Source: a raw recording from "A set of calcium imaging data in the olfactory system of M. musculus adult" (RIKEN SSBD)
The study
In vivo two-photon GCaMP imaging (variant not recorded) in the olfactory system of living adult mice, comparing activity under different nasal airflows and during odors at several dilutions. GCaMP brightens when calcium rises.

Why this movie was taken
It is one of many recordings, the continuous-airflow condition for valeraldehyde 1:100000; a companion has periodic airflow, one artificial sniff per 0.6 s. Odor, dilution and airflow are inferred from file labels; the odor itself may be pulsed. The target is the olfactory bulb, mitral/tufted cells (dendrites in glomeruli, inferred). Both panels show the same 509 x 24 µm strip, 0.66 µm per pixel. Top: gray fluorescence, lightly smoothed. Bottom: dF/F against the mean of 41-46 s, blurred by 4 µm: black no change, red +30%, yellow +80%, white +150% or more, blue -25%, cyan -50%. The 188 frames are 0.106 s apart, each the mean of 3 scans, covering 41.0-60.8 s of a 315 s recording. Stimulus times are not recorded; the first of six presentations is inferred to start at about 48 s, from sampled trials of the series. No motion or bleaching correction; the recording may be uneventful.

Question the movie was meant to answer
Does fluorescence change around the inferred odor time under continuous airflow and, if so, where, when and in which direction?

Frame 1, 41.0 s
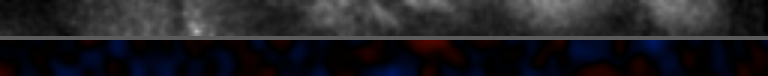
Mitral and tufted cells, the output neurons of the olfactory bulb, are probably what carries the GCaMP here. In the mouse bulb, sensory neurons expressing the same odorant receptor converge on shared glomeruli, where they release glutamate onto the apical dendritic tufts of these cells. Depolarization and spiking let calcium into the tufts, while periglomerular and granule cell inhibition can hold it down, so an odor may raise calcium in some glomeruli and lower it in others. Normally each inhalation delivers odor in a pulse; nasal airflow can also drive sensory neurons mechanically. Continuous flow removes that artificial sniff rhythm, so the test is whether very dilute valeraldehyde, an aldehyde, still engages the bulb, and where.

At 41.0 s, about 7 s before the inferred odor onset, the tissue appears to be at rest. Resting GCaMP fluorescence forms several hazy patches roughly 50-80 µm across, separated by dimmer gaps, which fits dendritic tufts in neighboring glomeruli, though the strip is too narrow to outline them. A compact bright spot just beside one patch, across a narrow dim gap, could be a small soma or thick dendrite at the glomerulus's border. Weak rises and falls are scattered without filling any patch, as expected from photon noise, so no glomerulus is distinctly active; small spontaneous activity cannot be excluded.

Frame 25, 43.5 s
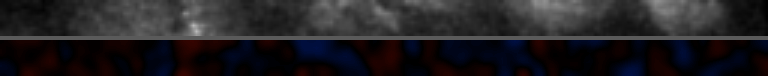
The glomerular tufts show no sustained response, but their resting calcium may not be perfectly still. The second glomerulus-like patch from the end opposite the compact bright spot falls slightly below its average at 42.3-42.7 s, rises modestly above it at 43.1 s, and is near baseline again by 43.5 s. Its outer neighbor is slightly raised during the dip, so a uniform brightness change across the strip cannot explain both.

Because these weak swings span much of a patch, photon noise alone now looks less sufficient than I suggested at 41.0 s. They could be spontaneous tuft activity, as synchronized firing of sister mitral/tufted cells can modulate a whole glomerulus, but slight uncorrected tissue movement could do the same. A dip below the 41-46 s mean need not be inhibition; it may only be the trough between spontaneous rises. All this precedes the inferred odor onset by over 4 s, so a later response must be larger or last longer.

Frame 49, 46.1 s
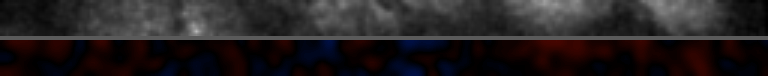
The glomerular tufts are still in their resting state, with weak calcium fluctuations that do not build into a response. The middle patch brightens modestly at 44.0 s, is back at or below its average by 44.4 s, and stays near or slightly below it through 46.1 s. The outermost patch, opposite the compact bright spot, instead dips around 44.8-45.2 s and then recovers, while its inner neighbor sits slightly high from 45.2 s on. That last rise is too weak, and within the range of earlier swings, to call a response.

Because the patches vary at different times, a shared laser or airflow effect is unlikely to explain everything. Separate spontaneous firing in each glomerulus's mitral/tufted cells could do so, as could noise. The compact spot hardly moves, arguing against large sideways drift, but not small depth shifts. About 2 s before the inferred odor onset, this sets the resting variability that any odor response must exceed.

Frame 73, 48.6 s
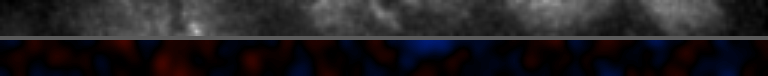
The glomerular tufts show no sustained odor response by 48.6 s, about 0.6 s after the inferred onset. The second patch from the end opposite the compact spot, already slightly raised, brightens most clearly at 46.9 s, by less than 30%, but is back near its average by 47.4 s. A brief spontaneous burst among its mitral/tufted cells is possible. The return within about 0.4 s is quick for many GCaMP variants, however, so noise or slight tissue movement remains plausible.

The middle patch is raised at 46.5 s, falls below its average at 47.4-47.8 s and largely recovers by 48.6 s. That fall begins before the inferred onset, so it is weak evidence for odor-evoked inhibition. The outermost patch keeps switching direction, and the faint late rise beside the compact spot is no larger than earlier flicker. Odor travel, receptor transduction and GCaMP's own rise all add delay, and the onset is itself uncertain, so a response could still follow.

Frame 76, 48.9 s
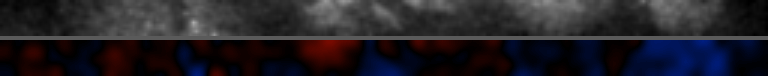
About 0.8-0.9 s after the inferred odor onset, two glomerulus-like patches change in opposite directions, but I would not yet call it an odor response. The outermost patch, only slightly low at 48.7 s, drops about 7-8% below its average across most of its area by 48.8 s and remains there at 48.9 s. Over the same frames, the middle patch brightens along one side, by less than 30%, while the thin process beside it dims.

Opposite signs could reflect excitation of one glomerulus's mitral/tufted cells and periglomerular or granule cell inhibition of another's. However, both changes are hardly larger than the swings these patches made at rest, and a drop that takes about 0.1-0.2 s is fast for calcium clearance and GCaMP decay. The tissue also moves a little: the compact spot and the thin process shift by only about 1-2 µm, but a new bright point appears nearby, as a slight change in depth would produce. Resting fluctuation with a small tissue movement is therefore at least as likely; persistence once the tissue settles would favor a neural response.

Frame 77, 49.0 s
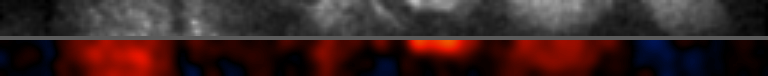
At about 1 s after the inferred odor onset, calcium may be starting to rise in the mitral/tufted tufts of several glomeruli at once. Within one 0.1 s step, the patch beside the compact spot brightens across roughly 80 µm, and the second patch from the opposite end brightens across much of its width, both by roughly 20-30%. A tuft cut by the strip's edge rises most, to roughly 40%. These are the broadest simultaneous increases so far. Odor-driven glutamate release could produce them, and a rise this quick is possible for a fast GCaMP.

Tissue movement still competes: new bright points line one edge of the patch beside the compact spot, and the strongest rise hugs the opposite edge. The nearly unchanged gaps argue against a uniform brightness shift, but not against a change in depth.

The opposing pair from 48.9 s is fading: the middle patch's rise narrows and the outermost patch's dip shrinks, weakening the excitation-inhibition reading. Persistence over the next frames is the test.

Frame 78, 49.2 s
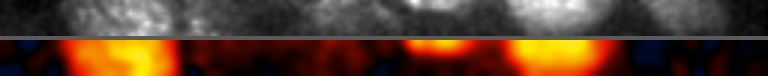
Three glomeruli are now clearly activated: calcium is surging in their mitral/tufted tufts about 1.2 s after the inferred odor onset. In the 0.1-0.2 s since 49.0 s, the patch beside the compact spot and the second patch from the opposite end climb from roughly 20-30% to about 60-90% above baseline, and the tuft cut by the strip's edge reaches a similar level. The rises fill patches about 70-80 µm wide and stop sharply at their borders, as expected if receptor-matched sensory axons release glutamate onto all the tufts within one glomerulus.

The middle and outermost patches stay near baseline, as do the gaps, so the response is selective. Tissue movement, which I weighed heavily at 49.0 s, can no longer explain most of this rise.

The timing fits dilute valeraldehyde reaching the epithelium, so odor is the probable cause. In the companion recording of the same field under periodic airflow, the same three glomeruli surge within about 0.1 s of this time, which makes a chance spontaneous event unlikely; a valve or flow disturbance common to both recordings is not excluded without a blank. The outermost patch's dip has nearly gone, leaving no convincing inhibition.

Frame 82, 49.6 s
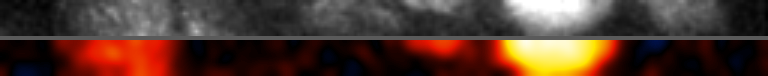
The three activated glomeruli now part ways: mitral/tufted calcium falls in two but stays high in the third. The patch beside the compact spot and the edge-cut tuft peak near 49.3 s, at roughly 80-110%, then drop to about 30-40% by 49.6 s. The second patch from the opposite end climbs to about 120-150% by 49.3-49.5 s and holds there. The middle and outermost patches stay near baseline, with no convincing inhibition.

The quick fall suggests that firing dropped sharply in two glomeruli, probably through periglomerular inhibition, reduced glutamate release or a brief sensory input. Since all share one airflow, the holdout may receive stronger or longer input from a receptor more sensitive to this dilute odor; slower clearance of a larger calcium load could contribute. The compact spot stays in place, so sideways movement cannot explain the split.

This fast decay weakens my 48.6 s argument that a 0.4 s return was too quick for calcium.

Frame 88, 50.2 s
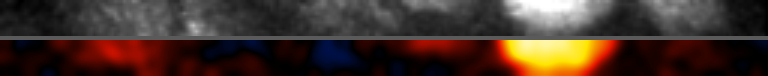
The mitral/tufted cells of the two weaker glomeruli fire a second burst, so their activity is repeating rather than simply ending. In the patch beside the compact spot and the edge-cut tuft, calcium climbs again from about 30% at 49.7 s to roughly 60-80% at 49.9 s, then falls to about 15-25% by 50.2 s. The second peak is smaller and comes about 0.6 s after the first. The third glomerulus stays near 120-150%, sagging slightly at the end.

The shared timing suggests a common drive. The interval resembles the companion's 0.6 s sniff, which is unexpected under continuous airflow. The patch beside the compact spot follows every sniff in the companion but showed no such rhythm here before the odor, so a mislabeled condition or steady breathing flow is unlikely. In rats, too, steady nasal airflow induces no slow respiratory rhythm in the bulb [PMC3027679]. Pulsed odor delivery or bulbar feedback remains possible, and two peaks do not prove a rhythm. The stronger glomerulus may bridge the gaps through stronger input or slower calcium clearance. My 49.6 s idea of one brief input now looks incomplete. A weak dip in the middle patch remains too small to call inhibition.

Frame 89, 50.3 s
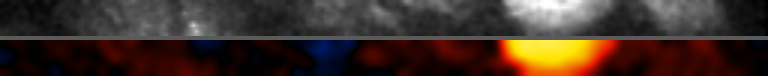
The mitral/tufted cells of the two weaker glomeruli are now nearly back at rest, and calcium in the strongest glomerulus has begun to fall too. Within 0.1 s, the patch beside the compact spot drops from roughly 15-20% to about 5% above baseline and the edge-cut tuft halves to about 10%, while the second patch from the opposite end eases from about 110-120% to roughly 90%.

A common lull in sensory input probably explains the shared decline. The strongest glomerulus loses a much smaller fraction of its signal, so its cells are probably still firing, though slower clearance of a larger calcium load could look the same.

The weak dip along one side of the middle patch persists, but at this size it could still be noise or slight movement rather than inhibition. If the drive is rhythmic, as two peaks about 0.6 s apart suggested, a third should come near 50.5 s; its absence would weaken that idea.

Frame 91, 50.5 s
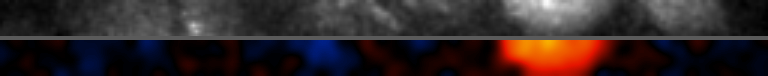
The third burst predicted for about 50.5 s has not come. The mitral/tufted cells of the two weaker glomeruli are back at rest, and calcium in the strongest glomerulus keeps falling. Its tuft signal drops steadily from roughly 80-90% to about 50% above baseline in 0.2 s, with no pause or rebound. The missing peak weakens the 0.6 s rhythm, though a late or weaker burst could still follow.

The steady fall makes me less confident than at 50.3 s that these cells are still firing strongly: calcium clearance and GCaMP decay after input drops could explain much of it. It is proportionally slower than the earlier falls in the weaker glomeruli, so some residual firing or slower clearance of a larger load remains likely.

The dip along one side of the middle patch has kept its place for about 0.3 s, longer than most flicker. Weak inhibition by periglomerular or granule cells is possible, but it remains shallow enough for slight tissue movement to explain it.

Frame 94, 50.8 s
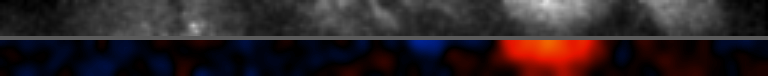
Calcium in the strongest glomerulus's mitral/tufted cells keeps falling, but more slowly: its tuft signal eases from about 50-60% above baseline to about 35-45% over 0.3 s, against a loss of about 40% of the signal in the 0.2 s before. The slowing fits roughly exponential calcium clearance and GCaMP decay once most input has dropped away. Some residual firing is still possible, but no new burst is needed.

The two weaker glomeruli do not fire again; instead both slip below baseline. The patch beside the compact spot sits about 3-4% low, small but larger than its own resting flicker, and the edge-cut tuft sinks to about 8% low by 50.8 s. Cells that have just fired hard may be briefly suppressed, by periglomerular inhibition or adapted sensory input, so their resting activity drops; slight movement cannot be ruled out for so small a change. It is now about 0.9 s after their second peak, so a repeating 0.6 s drive looks unlikely in this stretch.

The middle patch's dip deepens a little at 50.6 s, then is almost gone by 50.8 s. Brief inhibition could do this, but the swing is within its resting range.

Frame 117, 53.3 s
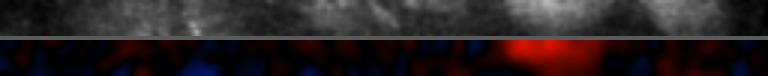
The strongest glomerulus's mitral/tufted cells become active again, so their response outlasts the other two by seconds. After its slow fall, the tuft signal bottoms out at about 30-40% above baseline near 51.1 s, rebounds to roughly 50-60% at 51.6-52.0 s, then declines to about 20-25% by 53.3 s. Clearance alone cannot raise calcium, so my 50.8 s view that no new burst was needed now looks wrong. Weak continuing sensory input, or recurrent excitation among sister mitral/tufted cells, probably sustains firing.

The two weaker glomeruli do not join in, so this late drive is either specific to one receptor channel or too weak to engage theirs. The edge-cut tuft stays about 5-10% below baseline until about 52.3 s and then partly recovers, while the patch beside the compact spot returns to baseline by about 51.6 s. The edge-cut tuft's dip began before the rebound, so a lasting after-effect of its own burst, such as inhibition or adapted input, explains it more simply than lateral inhibition driven by the rebound; slow drift may contribute.

The outermost patch dips along one edge during the rebound, but only by about 4-5%, which is within its resting flicker. The compact spot stays within about 1 µm, so sideways movement cannot account for the final fall.

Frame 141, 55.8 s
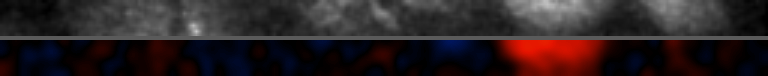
The strongest glomerulus's mitral/tufted cells stay active, but in uneven, weak bursts rather than a steady decline. Their tuft calcium goes from roughly 25-30% above baseline at 53.3-53.7 s to about 20% at 54.1 s, back to 30-40% at 54.6 s, down to about 15% at 55.0 s and up again to about 30% by 55.8 s. These swings span the patch and exceed the flicker elsewhere, so firing probably waxes and wanes with weak lingering input or recurrent excitation among sister cells. Depth shifts could add to them.

The signal roughly halves between 54.6 and 55.0 s, so clearance here can be quick; the slower fall at 50.5-50.8 s was therefore probably held up by residual firing. The two weaker glomeruli remain near rest. The outermost patch dips at 53.7 s and is slightly raised at 54.1 s, opposite to its active neighbor, but the two do not keep this relation, so lateral inhibition remains unproven.

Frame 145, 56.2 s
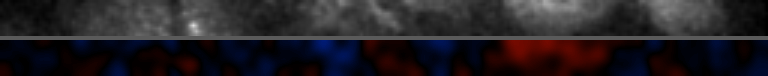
The strongest glomerulus's mitral/tufted cells come off their latest weak burst: tuft calcium falls step by step, from about 30% above baseline at 55.8 s to about 15% at 56.2 s. The decline runs through every frame, and halving in about 0.4 s matches the drop at 54.6-55.0 s. It therefore looks like another lull in firing, with calcium clearance and GCaMP decay setting the pace. It returns to about the level of the 55.0 s trough, from which activity recovered, so this need not be the end of the response.

The fall is uneven. By 56.2 s part of the tuft is almost at baseline while weak signal remains around it and spreads slightly onto its flanks. Different dendrites may quiet at different times, but a small tissue shift could also redistribute signal this way. The two weaker glomeruli stay at rest, and the middle patch's dip at 56.2 s is too brief to call inhibition.

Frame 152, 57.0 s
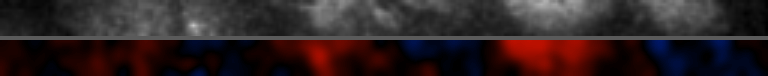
Calcium in the strongest glomerulus's mitral/tufted cells bottoms out and climbs again, so the lull at 56.2 s was not the end of its activity. Its tuft signal falls to roughly 5-10% above baseline at 56.4 s, recovers to about 15% by 56.7 s, wavers, and reaches about 20-25% at 57.0 s. Another weak burst, from lingering input or recurrent excitation among sister cells, is the likely cause.

The middle patch also changes: it stays low until about 56.5 s, then brightens to roughly 20% by 56.9-57.0 s. Its dip therefore lasted longer than I judged at 56.2 s. Release from inhibition followed by weak firing could explain the reversal, but so could spontaneous activity.

The patch beside the compact spot is faintly raised, while the outermost patch dips from 56.8 s. These opposing changes rule out a uniform brightness shift but not slight depth movement, and lateral inhibition remains unproven.

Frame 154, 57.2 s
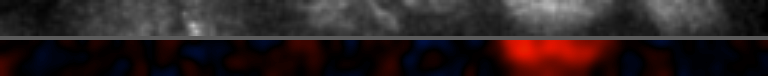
The strongest glomerulus's mitral/tufted cells continue the burst that began after the 56.4 s low: their tuft calcium climbs from about 20-25% above baseline at 57.0 s to roughly 30-35% by 57.2 s, while the other patches settle back to rest. Weak lingering input through its receptor channel, or recurrent excitation among sister cells, could drive this. The rise spans most of the patch but is weaker along one edge, so a small tissue shift may shape it.

The middle patch drops from about 20% to near baseline in 0.2 s. So short a rise makes the release-from-inhibition sequence I offered at 57.0 s less convincing; a brief spontaneous event, noise or slight depth movement would suffice. The faint rise beside the compact spot also fades.

The outermost patch's dip deepens slightly at 57.1 s, then largely recovers by 57.2 s while its active neighbor remains high. This weakens the case for lateral inhibition tied to that neighbor's firing, although a brief or delayed effect remains possible.

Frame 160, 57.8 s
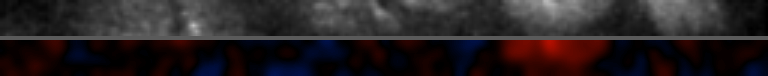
The strongest glomerulus's mitral/tufted cells pass the top of this weak burst and begin another lull. Their tuft calcium holds at about 30-35% above baseline until 57.4 s, eases to roughly 25% by 57.7 s, then falls to about 15% at 57.8 s, with a small part near the center still higher. Firing probably continued just enough to balance calcium clearance, then weakened. The last step is abrupt and rests on one frame, so a slight depth shift may exaggerate it.

This burst matches the one at 55.8 s but is smaller than the one near 54.4 s. Averaged second by second, the tuft's signal has dropped from about 35% at 52 s to about 15-20% by now, so the activity is slowly fading with weak bursts riding on the decline. The last three peaks are roughly 1.4-1.5 s apart, too slow for a 0.6 s sniff-like drive; fluctuating input or network excitation in this glomerulus fits better.

The other patches only flicker. The outermost shows no lasting dip while its neighbor is active, which again gives no support for lateral inhibition.

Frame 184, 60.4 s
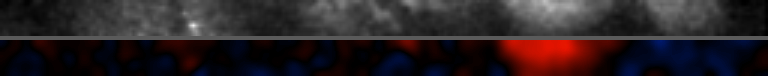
The strongest glomerulus's mitral/tufted cells pass through their longest recent quiet stretch, then become active again. Their tuft calcium sinks to roughly 10% above baseline at 58.3 s, makes only a low, broad swell to about 15-20% around 59.1-59.5 s, and slips to about 10% at 60.0 s. It then climbs to nearly 30% across most of the tuft by 60.4 s, while the compact spot barely moves, so sideways drift is an unlikely cause.

This is over 12 s after the inferred odor onset, and the signal stays at least slightly above baseline, suggesting low-level firing with irregular bursts. Lingering odor in this receptor channel or recurrent excitation could drive it. Before the odor the same glomerulus never rose above about 10-15%, and its average was near zero, so this tail is more than resting activity simply carrying on.

The two weaker glomeruli stay at rest. The outermost patch dips at 58.7 and 60.4 s but is slightly raised at 59.5 s, when its neighbor is also active, so lateral inhibition is still unsupported.

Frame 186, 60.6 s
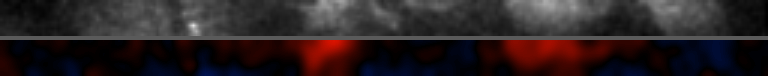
The middle glomerulus's mitral/tufted cells probably fire a brief burst of their own while activity in the strongest glomerulus wanes. Between 60.4 and 60.5 s, calcium on the middle patch's side nearer the compact spot jumps from baseline to roughly 25% above it, across about 30 µm, and it stays raised at 60.6 s. The thin process on the patch's other side hardly changes and the compact spot moves very little, so sideways drift is unlikely, though a local depth shift is not excluded.

This patch stayed near baseline during the 49.2 s surge and rose similarly, by about 20%, near 57.0 s. In the companion recording the same part of the patch also brightens briefly several times, once before the odor response. Spontaneous synchronous firing of sister cells therefore fits better than a delayed odor response, and makes noise, which I allowed at 57.2 s, less likely for that earlier event.

The strongest glomerulus eases from nearly 30% to about 20%, another weak burst subsiding. Its outer neighbor's dip already shrinks at 60.5 s, leaving lateral inhibition unsupported.

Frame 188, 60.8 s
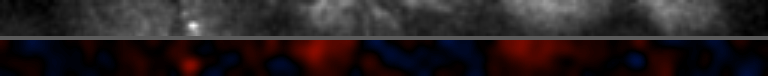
The mitral/tufted cells of both recently active glomeruli quiet together as the recording segment ends. Calcium in the strongest glomerulus's tuft eases from about 20% above baseline to roughly 10-15%, fading most on its side toward the outermost patch. The middle patch holds near 25% until 60.7 s, then drops to about 15%. Both falls fit weak bursts subsiding, with calcium clearance setting the pace. However, the compact spot sharpens and brightens in the final frame, and the thin process beside the middle patch changes shape, so a slight tissue shift may exaggerate the last step. The spot's rise is therefore not good evidence of firing. The outermost patch's dip returns at 60.7 s and mostly clears by 60.8 s, again too brief to show inhibition.

Overall, three glomeruli were excited about 1.2 s after the inferred onset, and one stayed irregularly active for seconds. The companion recording activates the same three at nearly the same time, so the surge is tied to the stimulus schedule and odor is the probable cause; without recorded stimulus times or a blank, this remains inference.

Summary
Sensory neurons sharing an odorant receptor excite the tufts of mitral/tufted cells within common glomeruli, and GCaMP reports the calcium that follows. The labelled cells and glomerular outlines are inferred here. From 41 to 48.9 s the tufts were near rest, with only weak, unsynchronized fluctuations. At 49.0 s three glomeruli began rising together, and by 49.2 s each filled sharply to its borders while its neighbors stayed near baseline.

The patch beside the compact spot and the edge-cut tuft peaked at roughly 80-110% near 49.3 s, peaked again at 60-80% near 49.9 s, and were at rest by 50.5 s; both then dipped slightly below baseline, the edge-cut tuft by about 7% until about 52.3 s. The second patch from the opposite end reached 120-150%, held until about 50.2 s, fell to about 40% by 50.8 s, then rebounded to 50-60% near 51.8 s. Its activity then faded slowly, with irregular weaker bursts, and was still about 10% up at 60.8 s. Selective, lasting input or recurrent excitation among sister cells probably sustained it. The middle patch showed brief events of its own near 57.0 and 60.5 s.

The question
Largely answered. Fluorescence clearly changes under continuous airflow: it increases in three glomerulus-like patches, starting at 49.0 s, about 1 s after the inferred onset, and is unmistakable by 49.2-49.5 s. Two responses end by about 50.5 s, when only the strongest glomerulus remains bright; it stays raised, in bursts, to the end. The middle and outermost patches do not join the surge. The only lasting decrease is the small dip that follows excitation in the two weaker glomeruli; dips elsewhere are shallow, brief and within resting flicker.

The cause is probably valeraldehyde. The companion, the same field under periodic airflow, shows the same three glomeruli surging within about 0.1 s of the same time, and the same one outlasting the others, so chance spontaneous activity is unlikely. There is still no recorded stimulus time or blank, and each condition is seen once, so a valve or flow disturbance is not excluded.

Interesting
1. Glomeruli sharing one airflow differ in duration: two quiet within about 1.5 s, while one stays active for over 11 s, a difference repeated in the companion. This could reflect receptor sensitivity, lingering odor or local recurrent excitation. The difference is clear; its cause is not. Repeated trials across dilutions, with glutamate imaging or sensory-axon calcium imaging, would separate input from network activity.

2. The two weaker glomeruli peak twice together, about 0.6 s apart, despite continuous airflow. The patch beside the compact spot follows every sniff in the companion but shows no 0.6 s rhythm here before the odor, so steady breathing flow is unlikely; pulsed delivery or shared feedback could do this. I am confident of both peaks but not of a rhythm, since no third came at 50.5 s. Recording nasal pressure, respiration and odor concentration would test it.

3. The middle glomerulus stays out of the surge, yet brightens by about 20-25% near 57.0 and 60.5 s, the second time over about 30 µm on one side. The same side brightens briefly in the companion, once before the odor response, so spontaneous firing of a subset of its dendrites is likely. Confidence is moderate, because depth movement is not excluded. Odor-free volumetric imaging with a calcium-insensitive reference would test it.

